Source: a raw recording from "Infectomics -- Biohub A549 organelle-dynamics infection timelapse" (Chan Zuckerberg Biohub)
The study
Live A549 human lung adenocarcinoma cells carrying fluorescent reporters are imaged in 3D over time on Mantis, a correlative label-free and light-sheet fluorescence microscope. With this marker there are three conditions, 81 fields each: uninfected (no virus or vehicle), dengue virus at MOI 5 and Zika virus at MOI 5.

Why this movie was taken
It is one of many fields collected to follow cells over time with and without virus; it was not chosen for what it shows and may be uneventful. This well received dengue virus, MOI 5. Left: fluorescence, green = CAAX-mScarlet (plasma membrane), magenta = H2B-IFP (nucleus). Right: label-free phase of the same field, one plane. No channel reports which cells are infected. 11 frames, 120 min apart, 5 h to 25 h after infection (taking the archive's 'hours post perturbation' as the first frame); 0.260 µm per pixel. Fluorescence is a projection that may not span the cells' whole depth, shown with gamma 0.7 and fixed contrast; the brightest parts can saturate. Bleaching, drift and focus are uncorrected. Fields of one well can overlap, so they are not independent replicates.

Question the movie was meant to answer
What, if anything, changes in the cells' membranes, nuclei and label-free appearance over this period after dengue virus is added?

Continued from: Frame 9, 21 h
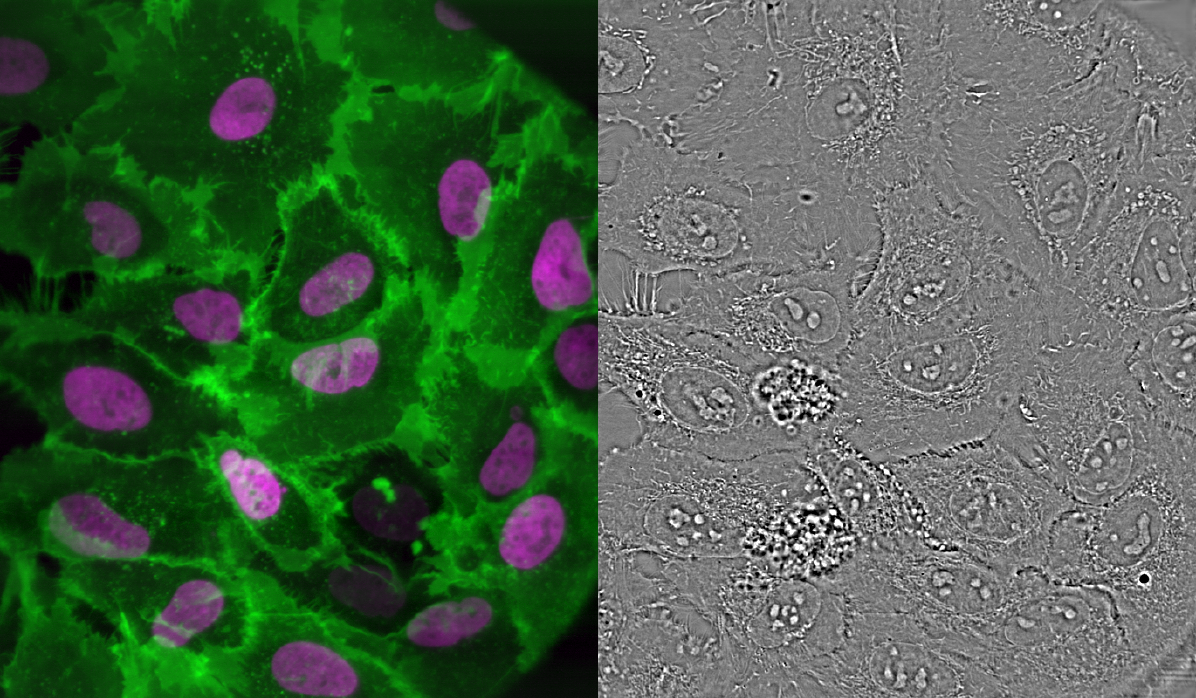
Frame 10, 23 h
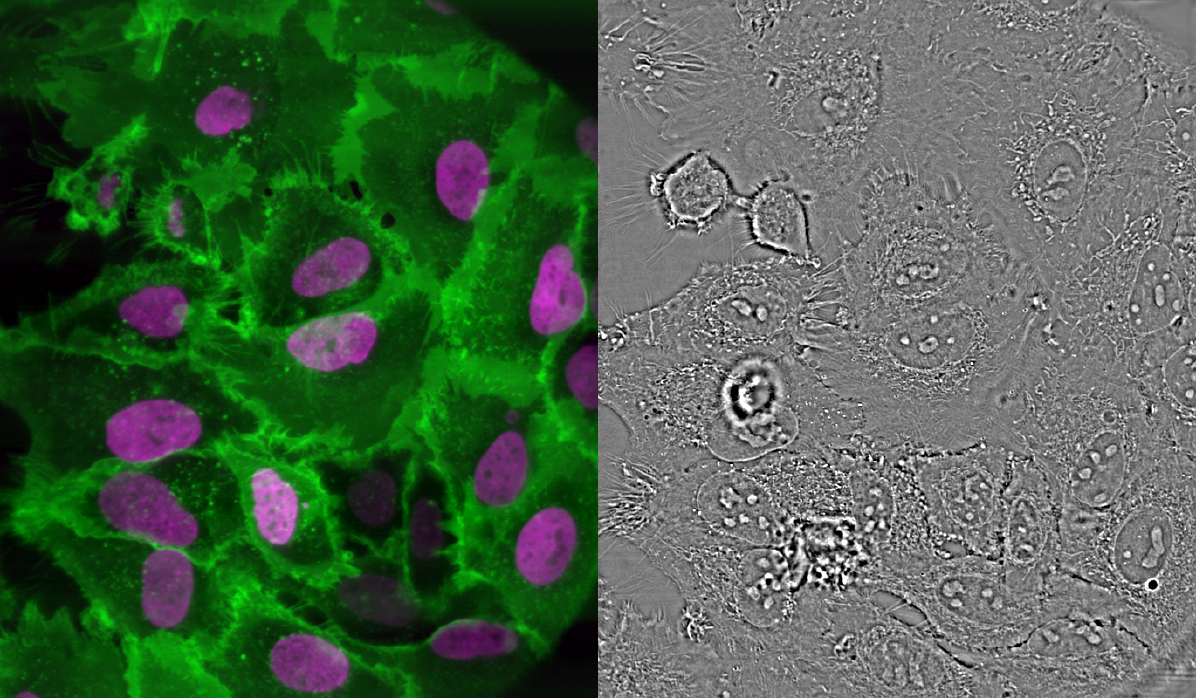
Cells are dividing again less than a day after virus was added: the flat cell at the upper left has most likely just completed mitosis. In its place sit two compact, rounded cells joined by a narrow bridge, each with a small H2B mass and fine retraction fibres. This fits late cytokinesis, after actomyosin ring constriction, although the mitosis itself fell between frames. Mitotic rounding probably helped enlarge the gap beside them.

The H2B-poor cell that carried CAAX-rich bodies has probably divided too. Its nucleus of about 240 µm² has given way to two of about 150 and 125 µm², with nucleoli, on either side of a new border; each holds roughly half the H2B signal of the undivided H2B-poor neighbour. The large bodies are gone, so they evidently did not prevent division. A dim neighbour crawling in is less likely, because the H2B signal is shared between the two.

The upper corpse now appears as a rounded, strongly refracting body over an intact cell, supporting extrusion above the layer. The H2B-bright nucleus keeps its dot, and its end bulge has broadened into a shallow lobe, so the squeezing has eased only partly. No new cell is blebbing, so dengue has not visibly stopped proliferation across this field.

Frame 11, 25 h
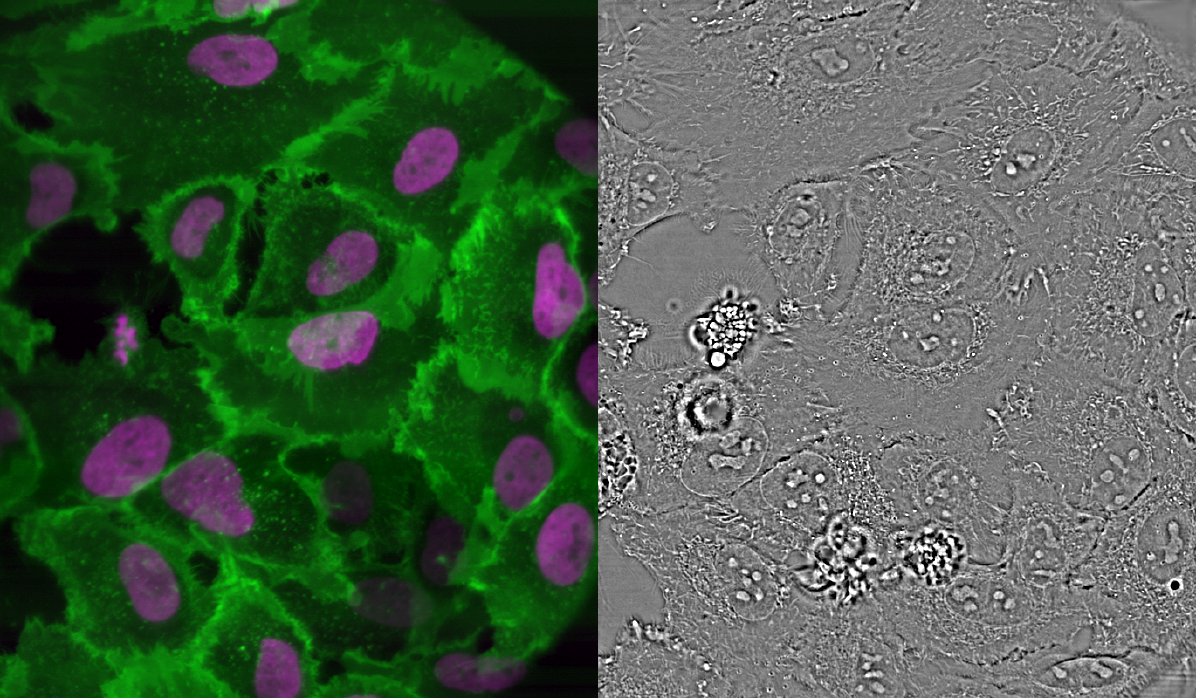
Another cell has collapsed while division finishes normally. The two daughters from the upper-left division have most likely flattened and moved apart, each with a larger interphase nucleus, which supports late cytokinesis at 23 h.

The cell just below them has lost its flat shape. Its smooth nucleus of about 190 µm² is now a ragged H2B clump, some 13 by 6 µm, beneath a vesicle-filled mass in phase, and a large gap has opened around it. Blebbing mitosis could look similar: in an uninfected field, small H2B clumps inside vesicle-like masses were followed by two interphase nuclei two hours later. Here the single dense mass and the faint, unbounded CAAX signal make death likelier, but it stays provisional. The H2B-bright cell has also probably died: its nucleus is gone, a new granular corpse lies nearby, and the dimmer neighbour with many CAAX puncta has moved into its place. A similar mass at the left edge may be a third.

Surviving cells keep nucleoli and spread membranes. Three uninfected fields formed no lasting corpses by this time, while two other fields of this dengue well held several, so death linked to this well is plausible. Those two fields already contained a dense mass at 5 h, however, too early to blame on dengue replication, and no marker shows which cells are infected.

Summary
These A549 cells form a motile, weakly ordered epithelial layer. Their cytoskeleton extends lamellae, pulls in trailing edges and bends nuclei, while membrane contacts continually form and give way. At 5 h the cells were spread but separated by gaps, with interphase nuclei and distinct nucleoli. One cell had probably divided by 7 h, and its daughters re-spread by 9 h. Crawling and spreading closed most gaps by 13–15 h, but contacts were still rearranging at 17 h. At 19 h two neighbouring cells collapsed into blebbing bodies, one with its nucleus shrunk to half its area. Survivors covered the wounds by 21 h, apparently by crawling in from the side, while granular corpses lay over intact cells. Around 23 h two further divisions probably finished, one in the H2B-poor pair. By 25 h another cell had collapsed around a ragged H2B clump beside a new gap, probably dying, and the H2B-bright cell had probably died too. Migration, repair, division and death therefore overlapped; dengue replication itself was never visible.

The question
Partly. Until 17 h, the membranes changed through spreading and contact rearrangement, nuclei moved and deformed without collapsing, and phase kept normal-looking nucleoli (5, 11 and 15 h). Gap closure, division and a steady fall in H2B brightness also occurred in three uninfected fields, so none is a dengue effect; the fall is probably mostly bleaching. From 19 h, some cells lost their flat membranes, phase showed vesicle-filled bodies, and nuclei shrank or disappeared; corpses persisted and more appeared by 25 h. The uninfected fields formed no lasting corpses; their vesicle-like masses at 21 h belonged to a cell completing division. Two other fields of the dengue well did contain dense masses, several by 25 h. Death is therefore the one candidate difference, and light alone explains it less well because the uninfected fields were imaged on the same schedule. It is not proven: each condition is one well, masses were already present in both other dengue fields at 5 h, no marker shows infection, and elsewhere A549 cells showed little death 28 h after dengue at MOI 5 (PMC3966871), with prominent death at 48 h (PMC3817122). Most survivors still had smooth nuclei, nucleoli and spread membranes.

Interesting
1. Dead cells seem to sit above a repaired layer (21–25 h), suggesting extrusion or crawling beneath corpses. Wound coverage is fairly certain; corpse height and mechanism are not. Full-depth stacks every few minutes, with actin and caspase-3/7 reporters, would separate extrusion from lysis and crawling from a purse-string.

2. One cell of the H2B-poor pair carried large CAAX-rich bodies in every frame from 5 to 21 h except 13 h, then probably divided by 23 h, each daughter nucleus holding about half the H2B of the undivided neighbour. These could be endosomal membranes, engulfed debris or surface folds in cells that still divide. Confidence is high for recurrence, low for identity. LAMP1 labelling, a membrane-impermeant dye and dengue NS3 staining would test this, with mock wells for comparison.

3. The H2B-bright cell had a dot against its nucleus at 7–9 h, clearly separate at 11 h, and probably died by 25 h. Another dot accompanied a lobed right-hand nucleus from 17 h to 25 h, and that cell survived. Micronuclei are likely, but one death and one survival cannot link them to it. Lamin and cGAS staining, plus lineage tracking across mock and dengue wells, would test any association.

